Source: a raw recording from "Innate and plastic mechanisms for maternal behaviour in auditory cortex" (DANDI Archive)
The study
The authors imaged calcium in excitatory or inhibitory neurons of the auditory cortex of female mice while playing pure tones, recorded pup distress calls, and calls morphed to be faster or slower. They ask how much of the cortex's sensitivity to pup calls is innate, and how experience with pups and oxytocin shape it.

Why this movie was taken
It belongs to the inhibitory-neuron set from pup-experienced virgin females (co-housed with a mother and litter). A C57BL/6 mouse was imaged in vivo by two-photon microscopy in left auditory cortex during prototypical pup calls, those with the most common interval between syllables (71b, j6a and 61f in the file metadata). Single grey panel: a calcium indicator (type not recorded) in inhibitory neurons; a cell brightens as calcium rises with firing. Sound times are not stored. Imaging rate 3.9 Hz; the clip runs 0 to 58.62 s (230 frames), from raw frames 677-910 of 1220. A centred running mean of 5 frames (1.3 s) and 1.1 px smoothing blur fast changes. Fine flickering grain is photon noise. Contrast is fixed; no motion or bleaching correction; scale not recorded; view may be rotated or mirrored.

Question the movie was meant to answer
Do inhibitory neurons in this field change brightness while prototypical pup calls are played, and if so which ones, when and how strongly?

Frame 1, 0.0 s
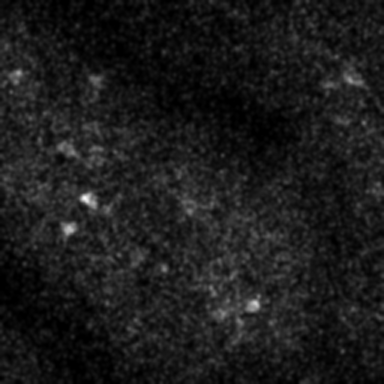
Inhibitory interneurons of the left auditory cortex are at work here in a living mouse. These GABA-releasing cells are a minority of cortical neurons, and in auditory cortex generally they sharpen the timing and selectivity of excitatory cells, either by silencing them directly or by inhibiting other interneurons. When an interneuron fires, calcium enters through voltage-gated channels and the indicator brightens, then fades over roughly a second as calcium is pumped out. The recording asks which of these cells pup calls drive, in a virgin whose cortex may have been retuned by living with a mother and litter.

At the start, the labelled cells are sparse, as expected for interneurons. A close pair of compact somata, one the brightest in view, and a distant rounded soma stand out, while several others are barely above background. The pair's angular outlines suggest the bases of dendrites, and the faint haze between cells is probably out-of-focus dendrites and axons. Dark bands across the tissue may be shadows of surface vessels or sparse labelling.

A single frame cannot separate recent firing from high indicator expression or good focus, so the bright cells are not yet known to be active. Each soma's present level is the baseline for judging later change.

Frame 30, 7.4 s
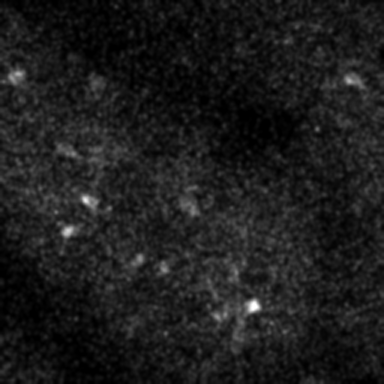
Individual interneurons raise and clear calcium on their own schedules, with no field-wide surge. The upper cell of the close pair dims by 1.3 s, nearly doubles to a peak near 4 s, sags by 5.5 s and partly recovers by 7.4 s. Its neighbour is weakest between about 4.5 and 6.5 s and only then brightens. The distant rounded soma rises a little early, dips near 4.9 s, then gains about 70% to become the brightest cell at 6.7 s. The soma at the field's edge beyond the pair does the most in relative terms: it falls to its low at 1.0 s and climbs about two and a half fold by 6.1 s. Rises and falls over one to two seconds fit short bursts of spikes followed by calcium clearance, so these cells' brightness reports activity as well as expression.

Brain movement is the main alternative. However, the somata keep their places to within a small fraction of a cell width, and they peak at different moments, whereas a shift in depth would change them together. Somata are deep enough that a few micrometres of axial movement alters their brightness rather little [PMC7318612]. Without sound times, none of these transients can be assigned to pup calls.

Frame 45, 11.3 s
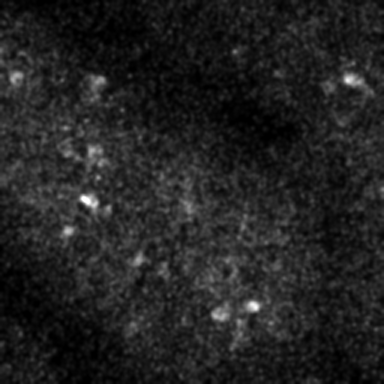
Calcium begins to rise in many interneurons at once near the end of this interval, as if a shared drive had arrived. Before that the cells are more independent: the upper cell of the close pair peaks at 8.2 s and sags by 10.0 s, the bright cell on the opposite side and the soma beyond the two above the pair rise with it, and the central soma peaks later, near 9.5 s. The distant rounded soma falls from its earlier peak, while its neighbour gains slowly.

Between about 10.5 and 11.3 s the upper cell climbs to its strongest level so far. The small soma touching it, the ring-like soma above the pair, the soma beyond that, the distant soma's neighbour and the bright cell on the opposite side brighten as well, so that roughly two thirds of the recognisable somata stand above their usual levels. The lower partner ends dimmer than it began and the central soma has declined, so the drive is selective. A small focal shift could add to this, but a shift should remove some somata as it brings others in, and none is lost. Common sensory input, a change in arousal and coupling between interneurons could each recruit many cells together; the frames do not say which.

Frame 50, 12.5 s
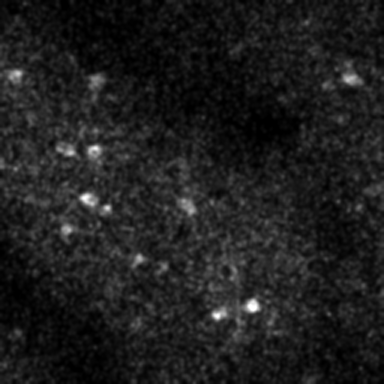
A shared calcium event reaches its peak across most of the labelled interneurons. By about 12 s the ring-like soma above the pair and its companion, the edge soma, the small soma between the pair and the distant cell, the central soma, the distant soma and its neighbour all rise, joining the upper cell of the pair and the small soma touching it, which are already bright. The ring-like soma is at about three times its usual level and the distant soma's neighbour at more than three times, so that neighbour is a recruited interneuron rather than an out-of-focus patch. The faint haze between cells also peaks around 11.5 s, which suggests that dendrites and axons take part.

The lower partner of the pair and the soma beside the small one do not follow, and the bright cell on the opposite side has begun to fall. Movement is an unlikely cause: somata stay in place and nearly all changes go the same way, whereas refocusing would trade one set of cells for another. The upper cell peaks near 11.8 s and then dims modestly, as calcium clearance would predict. Whether a call, another sound or a change in the animal's state triggered the event cannot be told here.

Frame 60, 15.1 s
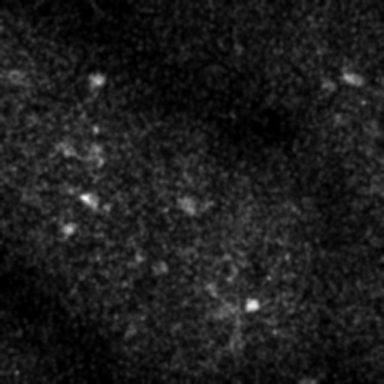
The broad calcium event dies away while a smaller set of interneurons fires again. The distant soma and its neighbour, the ring-like soma above the pair, the small soma and the edge soma all lose signal within a second or two, as expected when spiking drops and calcium is cleared; the neighbour falls to under a third of its 12.5 s level.

Against that decline, the upper cell of the close pair dips at 12.8 s, then climbs to a new and stronger peak at 14.1 s, about two and a half times its resting level, and drops by 15.1 s. The small soma touching it holds up over the same second, the bright cell on the opposite side stays raised, and the soma beyond the two above the pair doubles to a peak at 14.6 s. These cells lie far apart, so their joint rise is better explained by common input than by a local focus change. The lower partner, although much closer to the upper cell, stays level, which argues both against stray light from the upper cell and against a depth shift at that spot. The interneurons here therefore behave as groups that can be recruited separately.

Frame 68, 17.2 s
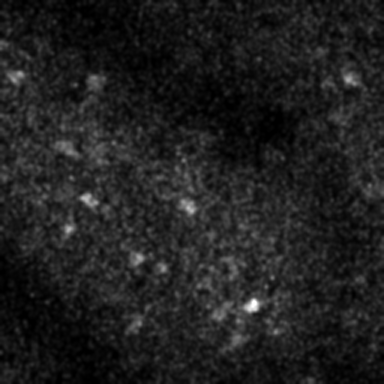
One set of interneurons falls quiet as another becomes active. The upper cell of the pair completes its decline by about 15.9 s and stays low, and the soma beyond the two above the pair loses half its signal over the same time, which suits calcium clearance in cells that had just fired together.

The central soma meanwhile rises to a broad high from about 16 s. The small soma between the pair and the distant cell roughly doubles between 16.4 and 17.2 s while the soma beside it barely changes, so the rise belongs to that cell and probably reports the start of a burst. The edge soma also recovers, and the distant rounded soma brightens modestly just before 17 s. Because all these somata keep their positions and rise at different moments, independent or partly shared firing explains the exchange better than a return of the tissue to another depth. The exchange could reflect mutual inhibition, since interneurons often target one another, but a single reversal cannot separate that from two unrelated inputs.

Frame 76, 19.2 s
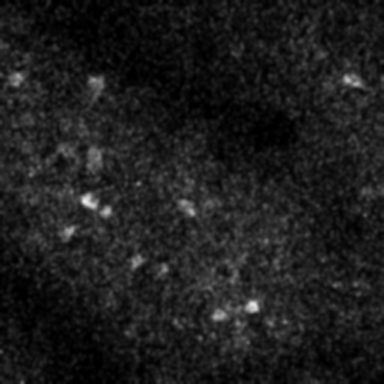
A burst in the small soma between the pair and the distant cell peaks and ends, and the co-active group around the upper cell of the pair then resumes. The small soma climbs to about three times its resting level at 18.2 s while the soma beside it changes little, then loses half its signal by 18.9-19.2 s, a time course expected of a burst followed by calcium clearance. The edge soma peaks with it, and the distant rounded soma and the central soma also stand high around 18 s before declining, so several cells probably shared part of this drive.

From about 18.4 s the upper cell of the pair rises from its low to nearly double, together with the small soma touching it, the soma beyond the two above the pair, the bright cell on the opposite side and the distant soma's neighbour. The lower partner stays flat. This is the same distant company that brightened around 14 s, apart from the neighbour, and its return strengthens the case for a common input to those cells. No response can be tied to a call.

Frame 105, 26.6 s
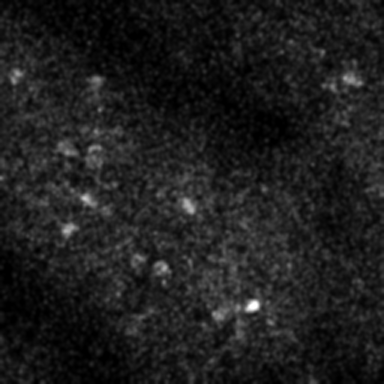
The same group of interneurons goes through two rounds of calcium rise and clearance together. The upper cell of the pair, the small soma touching it, the soma beyond the two above the pair and the bright cell on the opposite side are raised at 19.5 s, low around 21-22 s, high again at 23.3-23.8 s and mostly low by 26.6 s; in the second round each roughly doubles. Cells on opposite sides of the field keep step to within a fraction of a second, as common input would make them do.

Other cells follow different timing. The soma next to the small one more than doubles at 21.5 s, when the group is low, fades to its base at 23.8 s, and rises again by 26.4 s. It could be inhibited while the group is active, or simply have its own input. It looks filled at some moments and ring-shaped at others, but that difference is about as large as photon noise would make it. The small soma shares the 23.0 s rise, the central soma is low at 23 s and high from about 24.5 s, and the distant rounded soma climbs late, by 26.6 s. Somata hold their places throughout, so a swing between depths is not needed to explain this.

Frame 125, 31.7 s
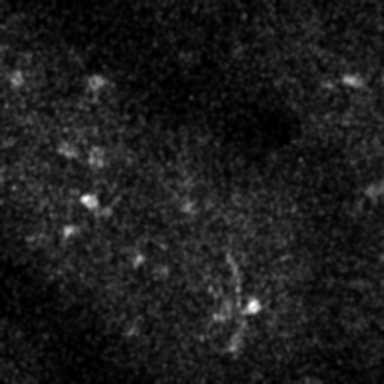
The distant rounded soma produces its strongest calcium transient so far, in two steps. It is raised until about 28.4 s, sags by 29.2 s, then gains about half again to saturate at 31.0 s and falls by 31.7 s, which fits a burst on top of a high resting level. A long beaded process that passes beside it brightens about three-fold near 31.7 s and fits a calcium-filled dendrite or axon, since no neurite grows that far in two seconds; whether it belongs to that soma is not clear.

The small soma between the pair and the distant cell again bursts alone, rising from 26.6 s to nearly two and a half times that level at 28.2 s and halving by 29.2 s, while the upper cell of the pair stays at its minimum. One of the two somata above the pair peaks at 30.5 s. The central soma holds until about 29.9 s and then declines as the upper cell, the soma beyond the two above the pair and the bright cell on the opposite side start to rise together at 31 s. The staggered peaks, with somata fixed in place, favour firing over a drift in depth. None can be linked to a call.

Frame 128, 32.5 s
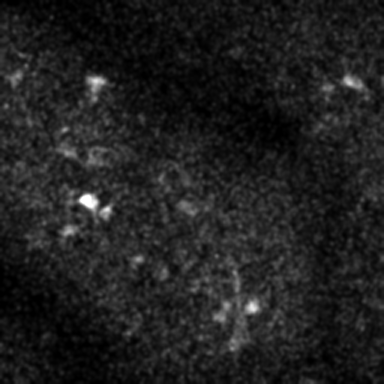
The co-active group of interneurons fires strongly. The upper cell of the close pair gains half again in 0.8 s to an intense, saturated body, and the small soma touching it more than doubles. At the same time the soma beyond the two above the pair gains about 70%, and the bright cell on the opposite side and the soma beside it rise more modestly. The lower partner is steady, the distant soma keeps falling from its 31 s peak, and the small soma declines, so the surge is confined to some cells.

With these interneurons distributed across the field and brightening in the same second, shared input is the most economical reading. The soma beyond the two above the pair now shows a tapering extension, probably a proximal dendrite whose indicator brightens as calcium rises in the cell. The long process beside the distant soma fades, as calcium would after a transient. A depth shift would have to lift only the group's members while leaving the lower partner, beside the brightest of them, unchanged.

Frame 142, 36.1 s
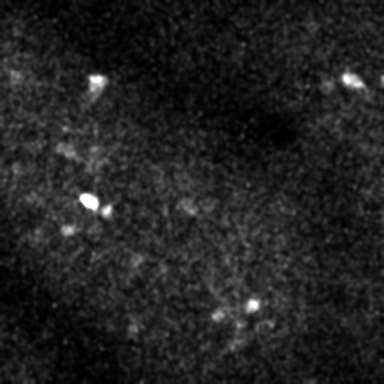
The co-active group holds high calcium for the whole 3.6 s, which implies sustained or repeated firing because calcium from one brief burst would have begun to clear. The upper cell of the close pair stays saturated, at least three times its resting level. The small soma touching it peaks at 33.5 s, sags near 35 s and recovers by 36.1 s; the soma beyond the two above the pair does the same, and so does the bright cell on the opposite side, whose sag comes slightly earlier. Even the upper cell's unsaturated rim dips slightly around 35 s, so saturation hides most of its share of this fluctuation. A pause and resumption common to cells this far apart points to a shared drive.

Most other interneurons do not take part. The edge soma, the small soma, the ring-like soma above the pair and the central soma stay near their lower levels, and the distant soma recovers only moderately, while its neighbour begins a slow rise. The group is therefore selected from the labelled population rather than carried along by a general increase in excitability. The drive could be sound, movement or arousal, and these frames cannot tell them apart.

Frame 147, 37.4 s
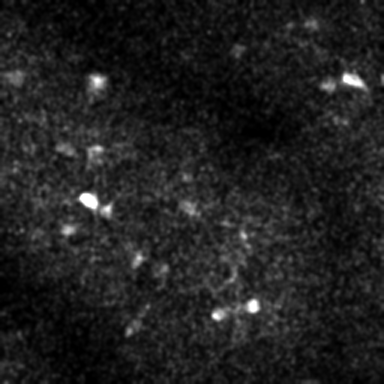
Activity spreads from the co-active group to much of the labelled population. The upper cell of the pair, the soma beyond the two above the pair and the bright cell on the opposite side are still intense, and from about 36.5 s more cells join: the ring-like soma above the pair and the small soma double, the soma beside the bright cell nearly doubles, the distant soma's neighbour rises by more than half, and the distant and central somata gain as well. The soma beside the small one also brightens. This is recruitment rather than exchange, since the newly bright cells add to those already active and no soma disappears.

Curved processes and bright spots between the central and distant somata brighten several-fold at the same time. They are probably dendrites or axons taking up calcium as their own cells fire, so the event reaches beyond cell bodies. The edge soma changes little. The soma beyond the two above the pair starts to decline after 36.3 s, so the first cells recruited may also be the first to stop. Interneurons firing together on this scale would inhibit local pyramidal cells, other interneurons, or both, depending on which types they are.

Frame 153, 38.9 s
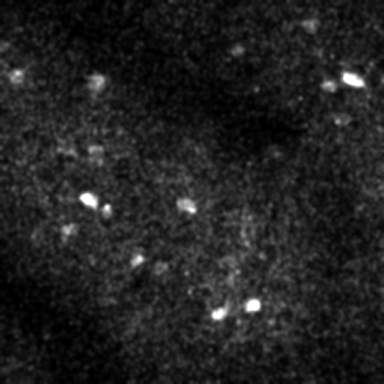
The population event reaches its widest extent, with about three quarters of the recognisable interneurons above their usual calcium level by 38.9 s. The distant soma's neighbour reaches more than four times its resting signal, the distant soma and the bright cell on the opposite side approach their maxima, and the small soma and the edge soma peak or near it. The central soma rises most late on, gaining about 70% from 37.4 to 38.9 s; its sharper outline is what a weak cell acquires as its calcium climbs above the haze.

The first members are already declining. The soma beyond the two above the pair loses about 30%, the small soma touching the upper cell and the ring-like soma above the pair lose signal, and the upper cell itself slips slightly from its plateau. Recruitment is thus ordered, with late cells still rising while early ones clear calcium, as would happen if activity passed through connected interneurons or if cells had different thresholds for one slowly growing input. The elongated process below the small soma and the curved process fade, in line with clearance in thin neurites. No cell has dropped out of view, so a drift in depth would not produce this pattern.

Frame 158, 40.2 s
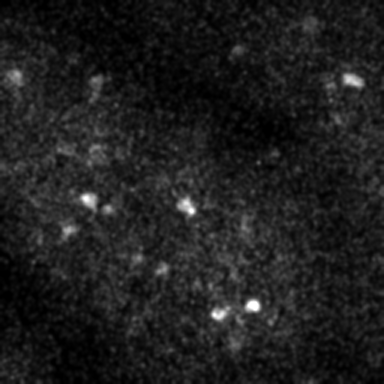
The population event ends in the order in which it began. The upper cell of the pair comes off its plateau and loses about a quarter of its signal, the small soma touching it and the soma beyond the two above the pair fall by nearly half, and the bright cell on the opposite side, the soma beside it and the small soma drop steeply after about 39.3 s. Declines of this size in about a second fit calcium clearance once firing stops.

The latest recruits hold on. The central soma continues upward to its peak at 39.9 s, more than three times its resting level, and appears two-lobed with a faint process above it, probably a dendrite that brightens with the cell. The distant soma stays near saturation and begins to slip only at the end, and its neighbour declines slowly. The lower partner of the pair remains level throughout. The central soma's lag of several seconds behind the upper cell argues against a depth swing, in which both would change at once, and favours either a delayed input or release from inhibition as the first group quietens. The second idea is a guess, as nothing here reports synaptic inhibition.

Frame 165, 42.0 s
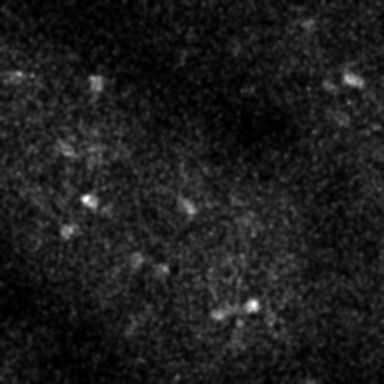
Calcium clears from the last cells of the population event. The central soma and the distant soma's neighbour each lose about half their signal between 40.2 and 42.0 s, the distant rounded soma falls by nearly 30%, and the edge soma and the bright cell on the opposite side also decline. These decays over one to two seconds are what clearance after prolonged firing would give, and the central soma narrows as its dimmer margins sink into the haze.

The decline is not complete or uniform. The upper cell of the pair stays at roughly one and a half times its resting level, and the soma beyond the two above the pair rises again by about half to 41.5 s, so the early group may still be receiving some drive. The small soma shows a minor, brief recovery near 41.5 s. Faint bridging and oblique processes between and beside the somata are too close to photon noise to interpret. A dark curved line below the central soma may be an unlabelled capillary. No call response can be assigned.

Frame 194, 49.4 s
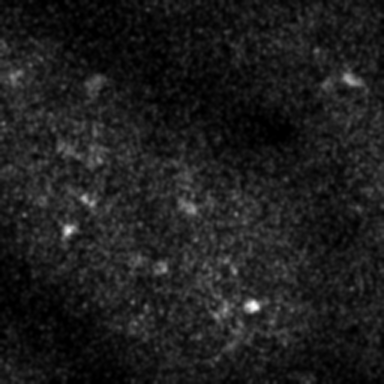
The co-active group switches off together, and later the lower partner of the pair fires without it. The upper cell and the soma beyond the two above the pair are both raised at 43.3 s and fall by nearly half by 44.5 s; the bright cell on the opposite side declines with them. A joint drop within about a second fits calcium clearance after a common drive ends. The upper cell then stays at its resting level, where only its brightest part stands clear of the haze as an oblique sliver.

The lower partner, which has varied less than most cells so far, doubles between about 46.1 and 47.6 s and then settles at a raised level to 49.4 s. No other soma shows a matching jump: the upper cell beside it stays flat, and the soma next to the small one is only modestly brighter. A rise confined to one cell while its neighbour stays quiet is the clearest sign in this interval of local firing. The distant soma shows a small transient of its own near 45.6 s, the central soma a weaker one near 45.1 s. The two cells of the pair therefore seem to receive largely different inputs. No call response can be assigned.

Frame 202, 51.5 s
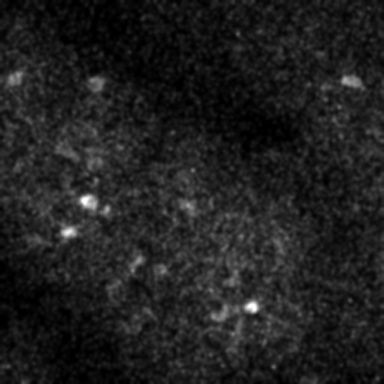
The upper cell of the close pair starts another transient, and its group follows more weakly. From a resting level at 50.1 s the cell more than doubles by 51.5 s; it looks like a thin V while dim and a full, rounded body when bright, as a soma does when its calcium lifts the whole profile above the haze. The small soma touching it triples from its low at 49.4 s, and the soma beyond the two above the pair brightens by about half. The bright cell on the opposite side has barely responded by 51.5 s, so the drive may be weaker or still building.

The lower partner stays raised and increases a little further, so both cells of the pair are now high together. Because the lower cell's rise came several seconds earlier on its own, this overlap need not mean that they share an input. The distant soma's neighbour and the small soma gain modestly, while the distant soma shows no lasting change. Somata hold their positions, which supports firing rather than a return to an earlier depth. No call response can be assigned.

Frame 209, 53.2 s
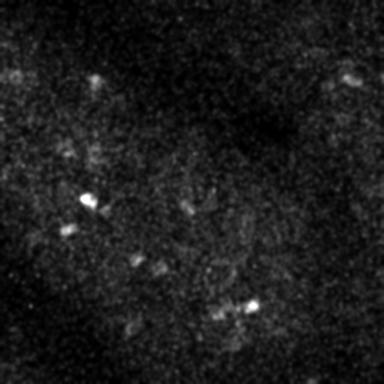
The co-active group peaks again, led by the upper cell of the close pair. That cell saturates at 52.2-52.7 s, about three times its resting level, and slips by 53.2 s. The soma beyond the two above the pair and the bright cell on the opposite side peak within half a second of it, and the distant soma's neighbour adds a small rise. The repeated company makes common input more convincing than chance overlap.

The members do not scale together. The small soma touching the upper cell is already falling after 51.7 s while the upper cell is still at its maximum, and its peak is under half of what it reached during the long event at 33 s, although the upper cell is almost as bright as then. That argues for a separate neuron with its own inputs rather than a lobe of the same cell, though a differently filled compartment remains possible. The lower partner remains high to 52.5 s and then eases. The small soma between the pair and the distant cell has a modest transient by 53 s, the edge soma is quiet, and the central soma stays near its resting level. No call response can be assigned.

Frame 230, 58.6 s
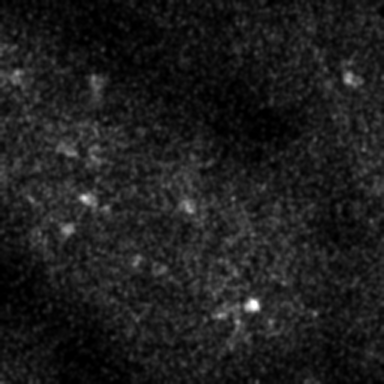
The co-active interneurons clear calcium, then produce one more joint transient. The upper cell of the close pair falls from near saturation to half by 54.3 s and to rest by 55.3 s, about the pace expected of clearance. It doubles again to a peak at 57.6 s and drops by 58.6 s. The small soma touching it and the soma beyond the two above the pair fall and peak with it, the latter more than doubling at 57.3 s, while the bright cell on the opposite side recovers only partly. The edge soma does the reverse, standing high at 54-55.5 s and low at 56.8 s, so it is driven separately or is inhibited when the group fires.

The lower partner holds in part through the first fall and then declines as the upper cell recovers. The distant soma stays bright, and background haze is no lower than at the start, so bleaching is not evident.

Across the clip, somata keep their positions and no cell leaves the view, so most of these changes are best read as calcium transients, many of them shared by the same few cells. A few micrometres of movement may still add to them. Without sound times, no pup-call response can be established or excluded.

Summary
Inhibitory interneurons release GABA and shape when, and to which sounds, excitatory neurons fire. Their spikes let calcium in, and the indicator reports it until calcium is cleared. In this sparse population, a group of cells scattered across the field rose and fell together: the upper cell of the close pair, the small soma touching it, the soma beyond the two above the pair and the bright cell on the opposite side. They were raised together near 12-14, 19.5, 23.5, 33-39, 52 and, more weakly in the last cell, 57 s. Two events drew in most of the labelled cells, one near 12 s and one at 36.5-40 s. In the second, the group fired first, the distant soma's neighbour peaked at 38.7 s and the central soma last at 39.9 s. Other cells also acted alone: the small soma at 18.2 and 28.2 s, the distant soma at 31.0 s and the lower partner at 47.6 s. Somata kept their places to within a small fraction of a cell width, the background pattern persisted when cells were bright, and recruited cells added to those in view rather than replacing them. Most changes are therefore probably calcium transients, although a few micrometres of movement cannot be excluded.

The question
The movie answers this in part. Inhibitory neurons do change brightness during the session, and most visible ones do so at least once. The upper cell rises at least three-fold, from rest near 17 s to saturation at 32.5-38 s and again at 52.2 s; saturation hides its true peak. The soma beyond the two above the pair and the distant soma's neighbour reach about four times rest, at 36.3 and 38.7 s, and the central soma about three times at 39.9 s. The lower partner doubles and the distant soma gains about 70% over its lower level. Whether pup calls caused any of this is not answered. Call times are missing, the transients come at irregular intervals, and a test for regular repetition was too weak to count as evidence against sound locking. A call response is neither shown nor excluded.

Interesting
1. A scattered group of interneurons keeps step across the field with no measurable lag. Correlations between its members are 0.80 to 0.87, and 0.57 to 0.77 when the long event is left out. In mouse visual cortex, PV and VIP cells are each highly synchronised, while one SST subtype is not [PMC6557841], and VIP cells of auditory cortex are activated by movement [PMC6751373]. The group may be one interneuron class driven by arousal, movement or sound. I am fairly confident of the synchrony, but the class and cause are guesses. Call times, running and pupil records, and post hoc typing would test them.

2. The wide event at 36.5-40 s recruits cells in order, with the central soma last as the first group declines. This could be a growing input meeting different thresholds, or release from inhibition as the first group quietens. The order is clear in this one event; the mechanism is not. Repeats, faster imaging and silencing one class would separate these.

3. The two cells of the close pair are neighbours but mostly act separately, whereas the small soma touching the upper cell follows it without scaling with it. Distance alone therefore does not set who fires together. The small soma could be a coupled neighbour or part of the same cell; its lag-free but unequal responses leave both open. A depth stack and paired recordings would decide.

